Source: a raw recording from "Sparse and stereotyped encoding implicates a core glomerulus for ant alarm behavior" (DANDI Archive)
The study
The authors image odour-evoked calcium responses in the antennal lobe, the brain's first smell centre, of living clonal raider ants (Ooceraea biroi). They give alarm pheromones, general odorants or paraffin oil (negative control), and ask how alarm pheromones are represented across glomeruli and how alike this is between individuals.

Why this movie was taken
It is one recording of many, not chosen for what it shows and possibly uneventful. A worker 91-98 days into adulthood received 3% 4-methyl-3-heptanone, an alarm pheromone, at 2.3-7.3 s. Olfactory sensory neurons express GCaMP6s (ObirOrco-QF2, 15xQUAS-GCaMP6s), brighter when calcium rises; their axons end in glomeruli. Right antennal lobe, two-photon; up is lateral, right anterior, though the picture may be rotated or mirrored. Left: fluorescence, dim planes brightened. Right: rise over the first two volumes, black 0% or less to white +150%; falls are not shown. Each frame is a maximum projection of 8 of 33 planes (35-140 µm deep), so depth is lost. 40 frames, about 1.2 s apart, 0-47.18 s; 0.385 µm per pixel. Sideways movement was corrected per plane; depth drift and bleaching were not. Movement or drift can cause speckle, patches or bright edges at right.

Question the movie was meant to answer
Does fluorescence change in the antennal lobe around the odour pulse, and if so where, when and for how long?

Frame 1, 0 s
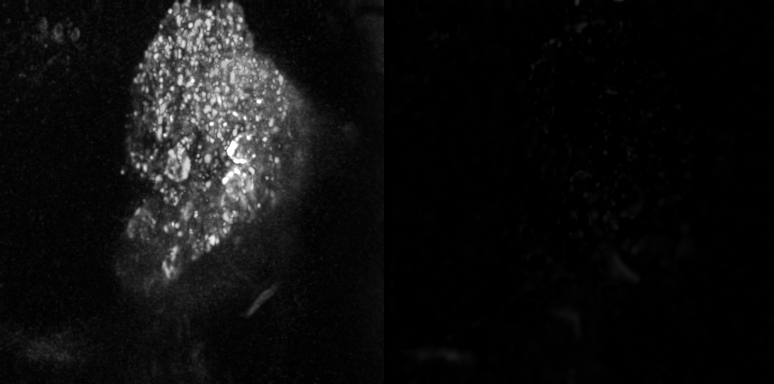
This is the right antennal lobe of a living ant, where olfactory sensory neuron axons from the antenna end in glomeruli. In insects generally, neurons expressing the same odorant receptor converge on one glomerulus; an odour opens receptor-Orco channels, spikes travel to the terminals, and calcium enters there to drive transmitter release onto projection neurons and local interneurons. Only the sensory neurons carry GCaMP6s here, so the movie reports the lobe's input, while its output and inhibitory cells stay dark. Ants have hundreds of glomeruli, and the experiment asks which of them 4-methyl-3-heptanone recruits: a few, or a broad set.

The odour has not yet arrived, so the lobe is at rest. The axons fill it with many small bright spots, probably clusters of terminals or swellings, and a few larger rounded structures that are probably individual glomeruli. Their brightness mixes sensor amount, terminal density and resting calcium, so a bright glomerulus is not necessarily an active one. The change map is almost black, as expected because this volume helps set the baseline; its faint specks and arcs, some outside the lobe, more likely reflect noise or slight movement than firing.

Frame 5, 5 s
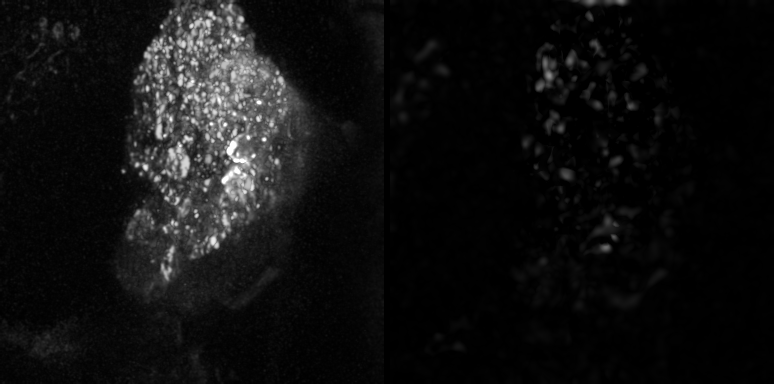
Some of the lobe's sensory input probably begins to respond, about 2.5 s into the pheromone pulse. A compact cluster of terminals near the lobe's lateral, posterior edge (if the stated orientation holds) is flat at 4 s and has risen by about 36% at 5 s, the clearest step in the lobe. Neurons that share a receptor send their axons to one place, so spikes from the antenna would load such neighbouring terminals with calcium together; odour travel time could explain the delay. In another trial of this odour in the same ant, the matching place also steps up at 5 s, which movement alone would be unlikely to repeat.

Depth movement probably contributes elsewhere. Scattered small spots rise from about 2 s, and by 5 s thin branching processes outside the lobe have come into view and light up in the change map too. Spots entering the imaged planes would mimic calcium entry. The bright arc inside the lobe is still almost unchanged, however, so the shift is small so far, and the larger rounded glomeruli show no matching rise.

A few other spots hold their place from 2 or 4 s through 5 s and could be weak responses or displaced terminals. Whether the rises fade after the odour ends at 7.3 s will help distinguish the two.

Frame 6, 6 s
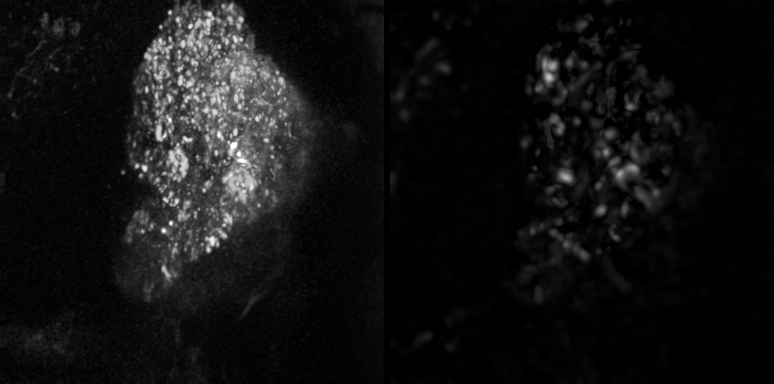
The lobe is still receiving pheromone, and its best candidate for a response strengthens: the terminal cluster near the lateral, posterior edge reaches about 63%, in the same place and with the same two-part shape. Calcium building up in terminals that keep firing would do this.

A larger structure now changes too. The rounded, probable glomerulus beside the bright arc looks smoother and fuller, and its interior is about 8% brighter than at 5 s. The change map shows a crescent of about 48% over its upper side and a weaker patch on its opposite flank. Terminals loading throughout the glomerulus could produce this, and the map would under-report sites that were already bright at baseline.

This glomerulus is less certain than the cluster because movement coincides with it. The bar of bright terminals along its rim disappears within the same second, the arc above it breaks up, and a process outside the lobe changes from a broad band to a thin line, the largest change in anatomy so far. Different tissue has therefore entered the imaged planes, and many of the small spots that strengthen across the lobe are probably displaced terminals.

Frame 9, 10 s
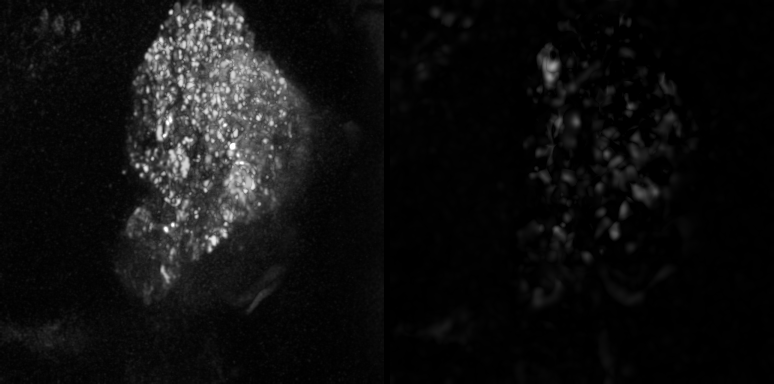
The lobe's apparent signal falls soon after the pheromone stops at 7.3 s, and at its best candidate site it falls slowly. The cluster near the lateral, posterior edge peaks at about 74% at 8 s and is still raised by 55% at 10 s, in the same place. Spikes ending at odour offset, followed by calcium extrusion and GCaMP6s's slow decay, would give such a tail, so lingering sensory input is likely here.

The rounded glomerulus is harder to read. Its upper crescent stays strong through 8 s and has dropped to about a quarter of its peak by 10 s, while the patch on its opposite flank hardly weakens. One set of terminals clearing calcium should fade more evenly, so a shifting edge probably shapes the crescent.

The tissue does move. The branching processes outside the lobe fade somewhat, the band at the opposite side broadens again, and many scattered spots weaken together, so the planes are probably returning toward their earlier depth. Fading alone therefore does not separate response from movement across the lobe; the cluster's stable place and slow decline make it the stronger case.

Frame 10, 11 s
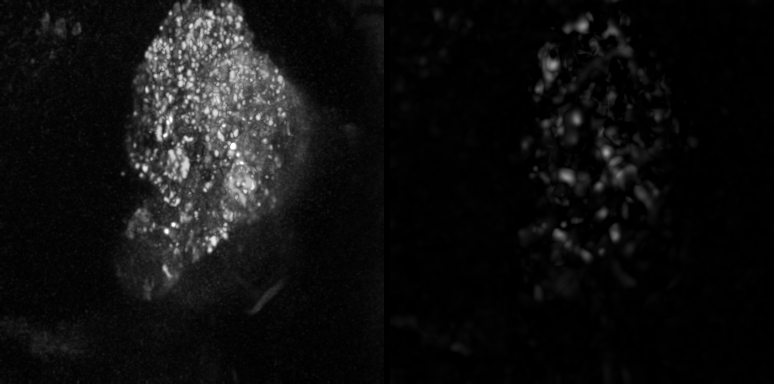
The lobe's apparent signal rises again about 4 s after the pheromone stopped, so calcium clearing from the terminals cannot explain the whole sequence. Some spots that were already raised strengthen in place, and new ones appear near the lobe's upper edge and in its middle. Some sensory neurons in other insects do fire when an odour ends, but that should brighten whole glomeruli.

Here the gain is mostly in small fragments, with a faint curved band across the upper lobe, and the anatomy changes with it. A dark curved gap opens around a cluster of bright terminals, and the forked process outside the lobe becomes a single thin strand. The tissue has therefore probably moved again, which weakens my idea that it was simply returning to its earlier depth.

The compact cluster near the edge keeps its place and internal pattern, slightly weaker than at 10 s. Slow calcium decay could do this, but so could terminals that remain displaced from their baseline depth.

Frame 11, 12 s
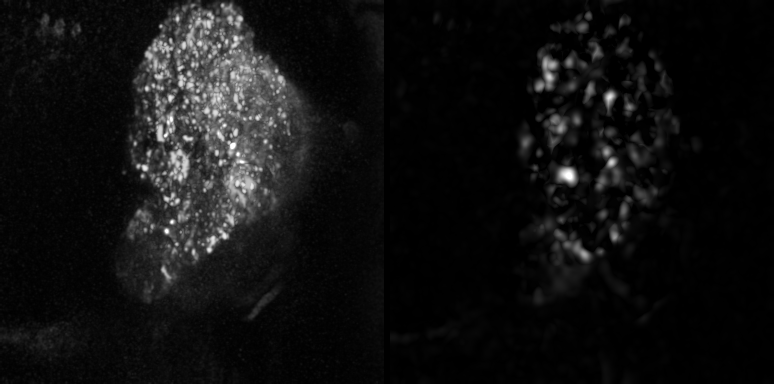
The lobe's apparent signal keeps growing about 5 s after the pheromone stopped, now with one standout. A spot already raised at 11 s in the cluster of bright terminals beside the dark gap about doubles and becomes the strongest rise in the lobe. Because it holds its place and is fairly even, it could be a small glomerulus, or part of one, loading with calcium. The time after the odour does not exclude this: in another ant given the same pulse, one glomerulus stays at more than two-thirds of its peak until about 18 s. A sudden doubling this late would still need delayed or renewed firing.

Movement is the likelier cause. The cluster itself changes outline, narrowing as the spot strengthens, so different terminals have probably entered the imaged planes. Many smaller spots across the lobe strengthen or reshape too, and outside it a broad band thins to a line that also registers as a rise. The edge cluster that rose during the pulse recovers from 43% to 66% at the same moment, so movement probably also modulates the brightness of that likely response. The tissue seems still to be drifting from its baseline depth.

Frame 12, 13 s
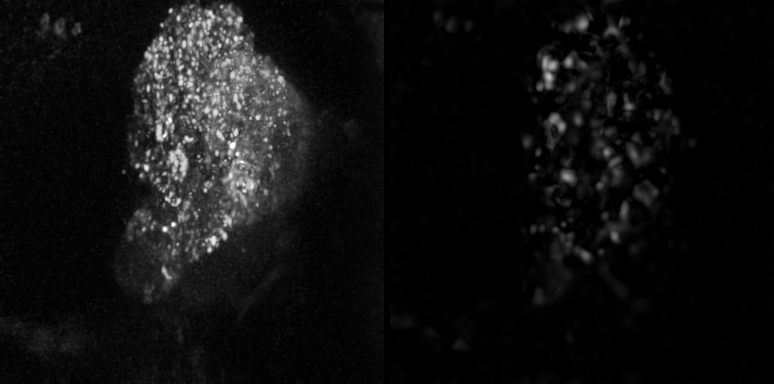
The lobe loses its standout rise within about a second, so the 12 s spot was brief and gives little support for a sustained response. It drops to roughly half its strength in place. Terminals that had stopped firing could clear calcium this fast, and GCaMP6s could probably follow, but a distinct spot in the upper middle of the lobe falls to about a third at the same time while others strengthen or reshape. One patch becomes a ring around a dark centre, unlike a glomerulus brightening or dimming evenly.

The anatomy again points to movement: the bright terminal cluster beside the dark gap changes outline, the strand outside the lobe fades, and the band on the opposite side broadens. I described this as continuing drift from baseline, but a back-and-forth shift now fits better.

The compact cluster near the lobe's edge keeps its pattern and nearly all its rise, about 62%, while these other sites collapse. It remains the steadiest candidate for lingering sensory input, though a persistent depth offset could add to it.

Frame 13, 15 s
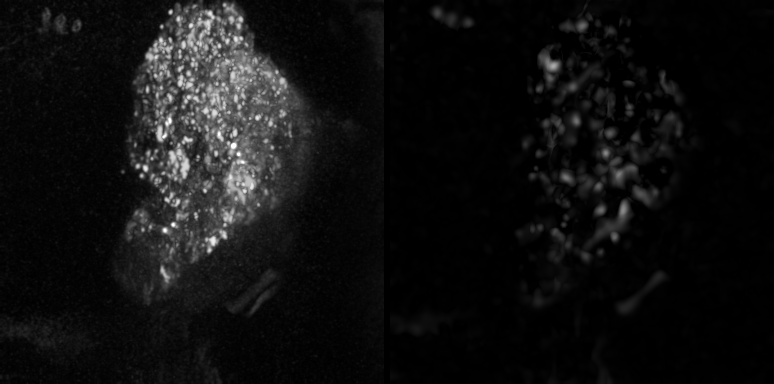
The lobe's rises are rearranged rather than simply fading about 7 s after the pheromone stopped. The compact cluster near the edge, which I called the steadiest candidate for lingering sensory input, is now clearly declining, to about 43%. It does so unevenly: its half nearer the lobe's end keeps about nine tenths of its rise while the other half loses more than half, leaving one bright patch beside a dark hollow. Decay after an odour is expected, and calcium could clear unevenly from neighbouring terminals, but a small depth shift that replaces part of the cluster would also do this.

The rounded glomerulus looks fuller, and the rise strengthens mainly along one of its sides, with a separate band on the other. Sensory axons loading with calcium should fill it more evenly, so a displaced edge remains likelier there.

Outside the lobe, the faint strand becomes two distinct parallel processes and registers as a rise, while the ring-shaped patch inside nearly vanishes. Changes this widespread, in both directions within about a second, fit renewed depth movement, laid over whatever response is still decaying.

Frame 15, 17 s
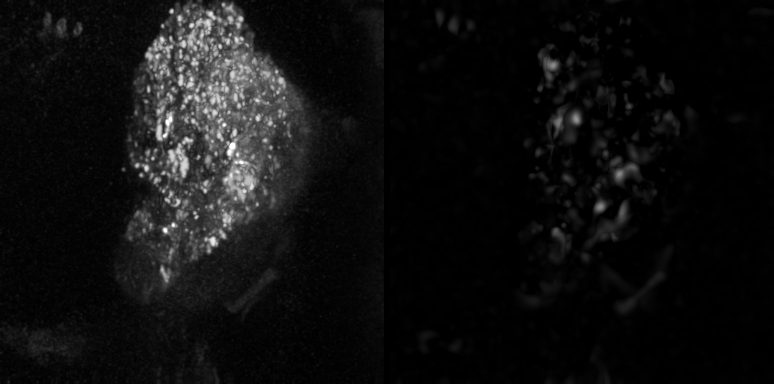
The lobe shows no new odour response, and this interval separates movement from what may be lingering input. The band of rise beside the rounded glomerulus nearly vanishes at 16 s and returns by 17 s, in step with the paired processes outside the lobe, which thin to one strand and then broaden again. Sensory terminals would have no reason to change calcium in time with those processes, but a back-and-forth depth shift would affect both. The bright terminal cluster beside the dark gap similarly flares at 16 s and fades at once.

The compact cluster near the lateral, posterior edge does not follow that reversal: it stays raised by about 35% throughout. Slowly clearing calcium would give such a steady remnant, about 10 s after the pheromone stopped, although a lasting depth offset could support it too.

Two small spots, one above the bright terminal cluster and one in the lower lobe, stay in place and strengthen through the reversal, so spontaneous or delayed calcium entry there is possible. A rise over part of the rounded glomerulus also persists and becomes more compact, but it remains uneven while an arc of bright terminals forms along its rim, so displaced terminals are the likelier explanation there.

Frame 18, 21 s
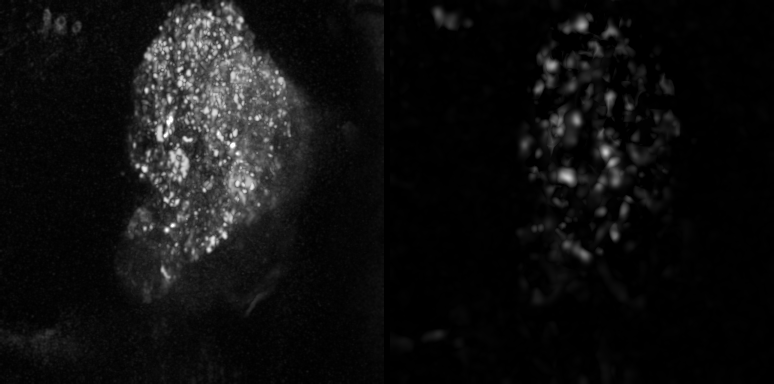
The lobe's input shows no new odour response about 13 s after the pheromone stopped; the tissue appears to alternate between two positions. A patch at the lower end of the bright terminal cluster rises at 18 s, fades at 19 s and returns stronger at 21 s. The processes outside the lobe are thin when this patch is strong and broader when it is weak. Rhythmic pumping of body fluid or muscle contraction could move the brain this way, though neither is visible, and sampling every 1.2 s could disguise a faster rhythm.

The lateral, posterior cluster that rose during the pulse now joins this alternation, at about 36, 20 and 39%, so movement dominates what is left of its rise.

The lower-lobe spot that I said persisted through the reversal nearly vanishes at 18 s and recovers at 19 s, so it is probably movement too. The spot above the bright terminal cluster stays put at nearly constant strength, making it a candidate for sustained calcium, although a lasting depth offset could also hold it up. By 21 s rises are stronger across the lobe, including its upper end, suggesting that slower drift adds to the oscillation.

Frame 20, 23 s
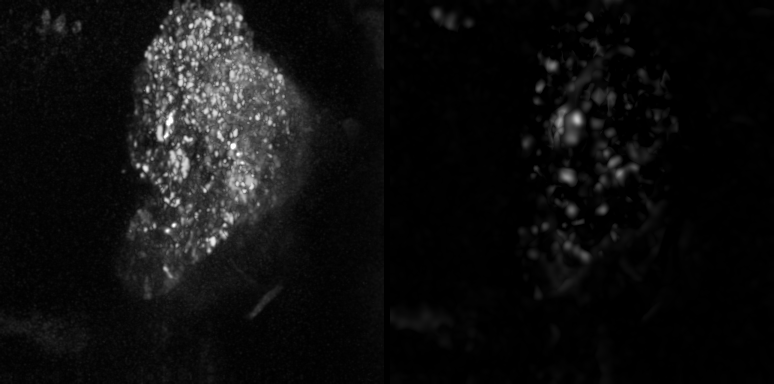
The lobe's scattered rises weaken about 15 s after the pheromone stopped, but one site goes the other way. Above the bright terminal cluster, the spot I had called the better candidate for sustained calcium stays strong while a dimmer, smooth second lobe fills in below it. It looks more like a compact glomerulus than the earlier fragments, so late or spontaneous input is possible. However, it appears to lie over or beside the dark gap, where a little light from displaced terminals would give a large percentage rise, and its immediate neighbour also strengthens and reshapes.

Movement still explains the wider pattern. The patch at the cluster's lower end weakens as the process outside the lobe broadens, matching their earlier relationship, but this position now lasts for two volumes instead of reversing at once. Faint bands also lengthen across the upper lobe and appear along its lower edge, more like shifted tissue boundaries than recruited glomeruli.

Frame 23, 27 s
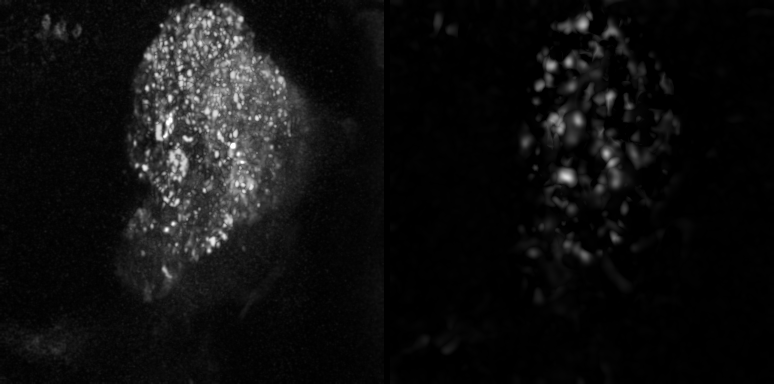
The lobe's input shows no new odour response about 19 s after the pheromone stopped, and the tissue keeps alternating between two positions. A small group of structures outside the lobe registers a rise at 23 and 25 s but much less at 24 and 27 s. The rise over the rounded glomerulus does the opposite, becoming compact at 24 s, fading at 25 s and returning at 27 s. Calcium entry in sensory terminals should not keep time with structures outside the lobe, so depth movement probably drives both. The lateral, posterior cluster that rose during the pulse has fallen to about 15% at 25 s and jumps to 36% at 27 s with the rest of the lobe, so that rebound is probably movement as well.

The spot above the bright terminal cluster and its smooth second lobe, which I thought might be filling with late input, dim by 24 s and do not regain their earlier strength, weakening that case. The patch at the cluster's lower end stays through both positions and is strongest at 27 s. Slow spontaneous calcium entry could do this, but the rises also spread across the upper lobe, so gradual drift beneath the oscillation is likelier.

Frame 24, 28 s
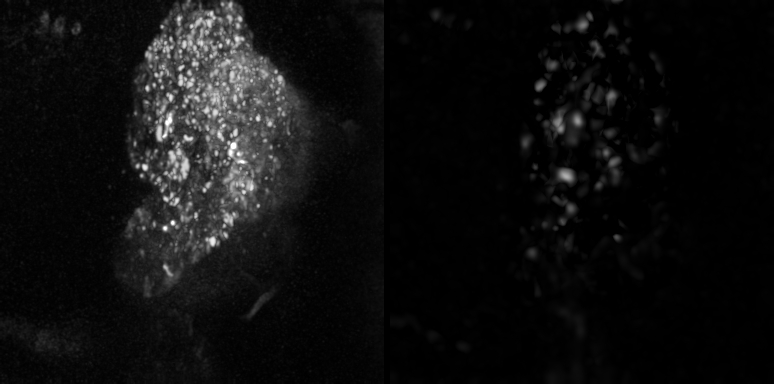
About 21 s after the pheromone stopped, the lobe's sensory input shows no new odour response, and the tissue has probably swung back toward its baseline depth. Many scattered rises weaken together within about a second, including the one over the rounded glomerulus. The process outside the lobe becomes broad and bright again yet registers almost no rise, so it is probably near its starting brightness. Terminals clearing calcium would not bring that process back into view. At this position the lateral, posterior cluster that rose during the pulse is down to about 14%, so little of that likely response remains.

The return is incomplete: a faint new band of rise appears below the lobe, and a streak inside it becomes a shallow arc. The small group outside the lobe stays weak, so its alternation with the rounded glomerulus does not continue here.

The patch at the bright terminal cluster's lower end and the spot above it, with its smooth second lobe, keep their shapes and dim only slightly. Sustained calcium there remains possible, but a residual depth offset could also hold them up.

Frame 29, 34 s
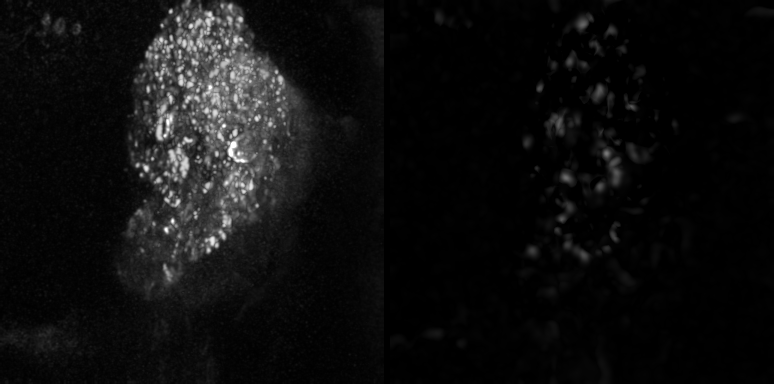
About 27 s after the pheromone stopped, the lobe's sensory input shows no new odour response, and the two sites where I had left sustained calcium possible now look more like moving tissue. The spot above the bright terminal cluster, with its smooth second lobe, is strong at 31 s but falls to about a third at 33 s and stays faint. The patch at the cluster's lower end does the reverse, weak at 31 s and strong at 33 s, as the process outside the lobe goes from broad to thin. Terminals clearing calcium could dim the first site, but a depth shift explains both opposite changes and the process. The lateral, posterior cluster that rose during the pulse is within about 4% of baseline by 34 s.

By 34 s many rises weaken and the outside process disappears, while a bright crescent reforms beside the rounded glomerulus. The change map shows no matching strong rise along that crescent, so these terminals were probably already bright at baseline and have come back into the imaged planes rather than newly fired.

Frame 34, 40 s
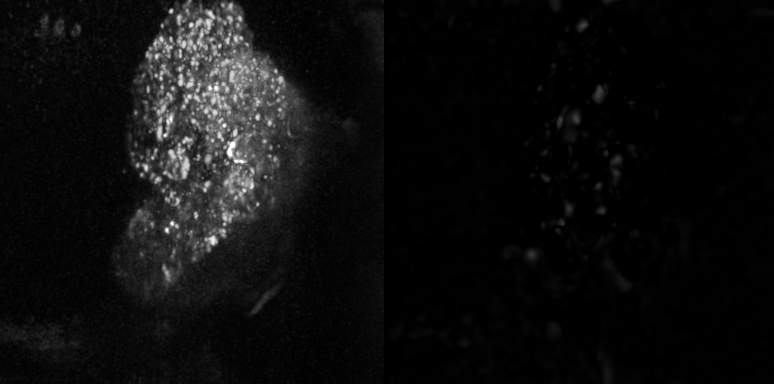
About 33 s after the pheromone stopped, the lobe's sensory input shows no new odour response, and its two most watched sites are swapping again. As the patch at the bright terminal cluster's lower end vanishes at 35 s, the spot above the cluster returns in its old place with its smooth second lobe, so my remark that it stays faint held only briefly. It persists to 39 s and dims by 40 s. Such reversibility fits terminals moving in and out of the imaged planes, though repeated spontaneous calcium entry is possible.

At 39 s the patch flares for one volume alongside rises across the lobe and curved bands along its upper and lower edges; nearly all weaken by 40 s. Sensory terminals would not fire as edge bands, so this is probably a brief shift. The outside process is thin at 38 s, before the patch flares, and broader at 39 s, so their earlier inverse relationship fails here, suggesting movement more complex than alternation between two positions.

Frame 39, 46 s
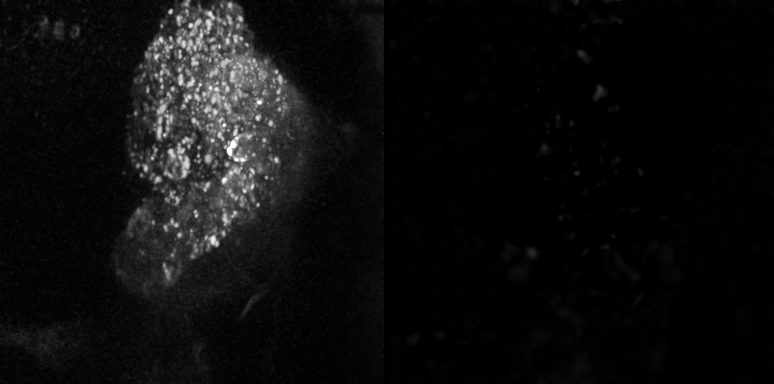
About 39 s after the pheromone stopped, the lobe's sensory input settles close to its starting pattern, with no new odour response. Rises flare across the lobe once more at 41 s, including over the rounded glomerulus, and most drop by 42 s; the rest thin out until only a few faint spots remain at 46 s. Terminals loading and clearing calcium could brighten and dim in about a second, but the flare is patchy, and as it fades the bright crescent beside the glomerulus becomes fuller with no matching rise. Those terminals were therefore probably already bright at baseline and have returned to the imaged planes. Bleaching may add to the decline: the lobe is about 12% dimmer than at the start, and falls are hidden in the map.

The spot above the bright terminal cluster loses its smooth second lobe. A compact spot in the upper middle of the lobe stays in place throughout, so sustained calcium there is possible, but it is isolated and far from the pulse in time.

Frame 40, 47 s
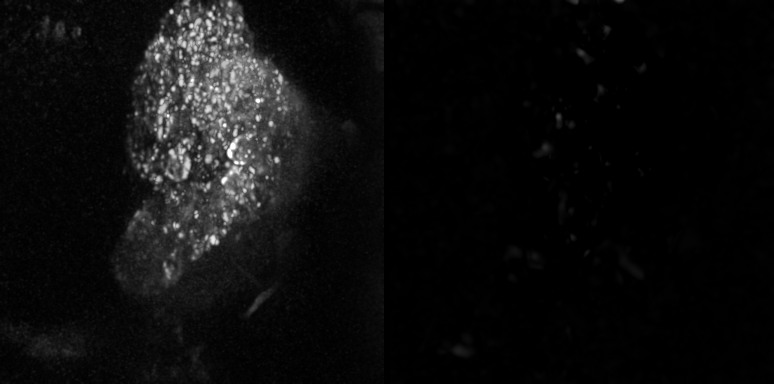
The lobe's sensory input ends the recording near its starting pattern, about 40 s after the pheromone stopped. The compact spot in the upper middle of the lobe, which I thought might hold sustained calcium, shrinks and dims within this one volume, so its case weakens. A small spot above the bright terminal cluster, beside the one I had been watching, strengthens while the patch at the cluster's lower end stays absent, so this is not their earlier exchange.

Small depth movements probably continue. The process outside the lobe brightens and broadens with almost no matching rise, so it is probably returning toward its baseline view, while a faint new rise appears elsewhere outside the lobe. The bright crescent beside the rounded glomerulus stays, again without a rise, which fits terminals that were already bright at rest.

Overall, the best evidence for a response to 4-methyl-3-heptanone is the compact cluster at the lateral, posterior edge, which stepped up during the pulse, outlasted it and has now returned to baseline. The rounded glomerulus is a weaker candidate because movement changed it at the same moment, and the later rises elsewhere are best explained by movement.

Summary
Olfactory sensory neurons carry odour signals from the antenna to glomeruli in the antennal lobe. When they fire, calcium enters their terminals, drives transmitter release and brightens GCaMP6s. Only this sensory input is labelled, so projection neurons and local interneurons are unseen.

At 0 s the axons fill the resting lobe with bright spots and a few rounded, probable glomeruli. During the pulse (2.3-7.3 s) a compact cluster of terminals near the lateral, posterior edge steps up between 4 and 5 s, peaks at about 74% at 8 s, and declines unevenly to about 35% at 17 s and 4% by 34 s. A rounded glomerulus also brightens from 6 s, but a bar of bright terminals on its rim vanishes at that moment, so the tissue has shifted in depth. Many other spots wax and wane until about 41 s while processes outside the lobe change shape. By 46-47 s the view is close to its start and the change map is nearly black, although the lobe is about 12% dimmer, probably from bleaching. A sparse response probably lies beneath strong movement.

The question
Fluorescence does change around the pulse, and one site is probably a true response: the edge cluster, from about 5 s, strongest at 6-8 s and outlasting the odour by at least 10 s. It is the clearest step-up in this recording and in another trial of the same odour in this ant, starting in the same volume. Another ant given this odour has a similar cluster in a similar place, rising at the same time. Its main glomerulus rises at 6 s and stays high until about 18 s, so slow decay is not unusual here. In related work on this species, 4-methyl-3-heptanone excites only a few of about 500 glomeruli (PMC11265976). My confidence is fairly high that the cluster responds, but lower about its size and duration, because movement modulates it: it dips at 11 s, recovers at 12 s and rebounds at 27 s.

The rounded glomerulus is possible, since its region also rises late in the pulse in the second trial, but movement at 6 s prevents a firm claim. The later rises elsewhere, such as those at 12, 21, 27 and 39 s, come with changing anatomy and are probably movement. A widespread, uniform activation is unlikely. Weak responses elsewhere, and falls in calcium, could be hidden.

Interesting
First, the edge cluster was quiet in a trial of another alarm pheromone, 6-methyl-5-hepten-2-one, in the same ant. It may belong to a glomerulus tuned to 4-methyl-3-heptanone, but that trial may have sampled a different depth, because the site was dimmer. Confidence is low to moderate. Interleaved odours and paraffin oil, with volumes aligned in depth, would test it.

Second, the brain moves before and after the odour: structures outside the lobe already differ between 0 and 1 s, and the largest single shift comes between 5 and 6 s. The ant may be pumping body fluid or reacting to the pheromone. My confidence in movement is high, in a link to the odour low. Filming the body during repeated pheromone and paraffin oil trials would test it.

Third, a crescent of terminals beside the rounded glomerulus is bright at 0 s and again at 47 s, while the bar on its rim returns only in part. In honeybees, axons from one class of antennal sensillum branch mainly in a glomerulus's outer region (PMC4148592), so these could be similar caps with dense sensor or high resting calcium. I am moderately sure they are anatomical. A calcium-insensitive co-label and synaptic staining would separate these causes.

Fourth, the lobe's lower end contains a smooth, dim region with few bright spots throughout. It may receive fewer Orco-expressing axons, express less sensor or lie deeper; in another ant, about a fifth of glomeruli survive loss of Orco (PMC11160473). Confidence is low. Orco and synapse staining, registered to the live volume, would show which.

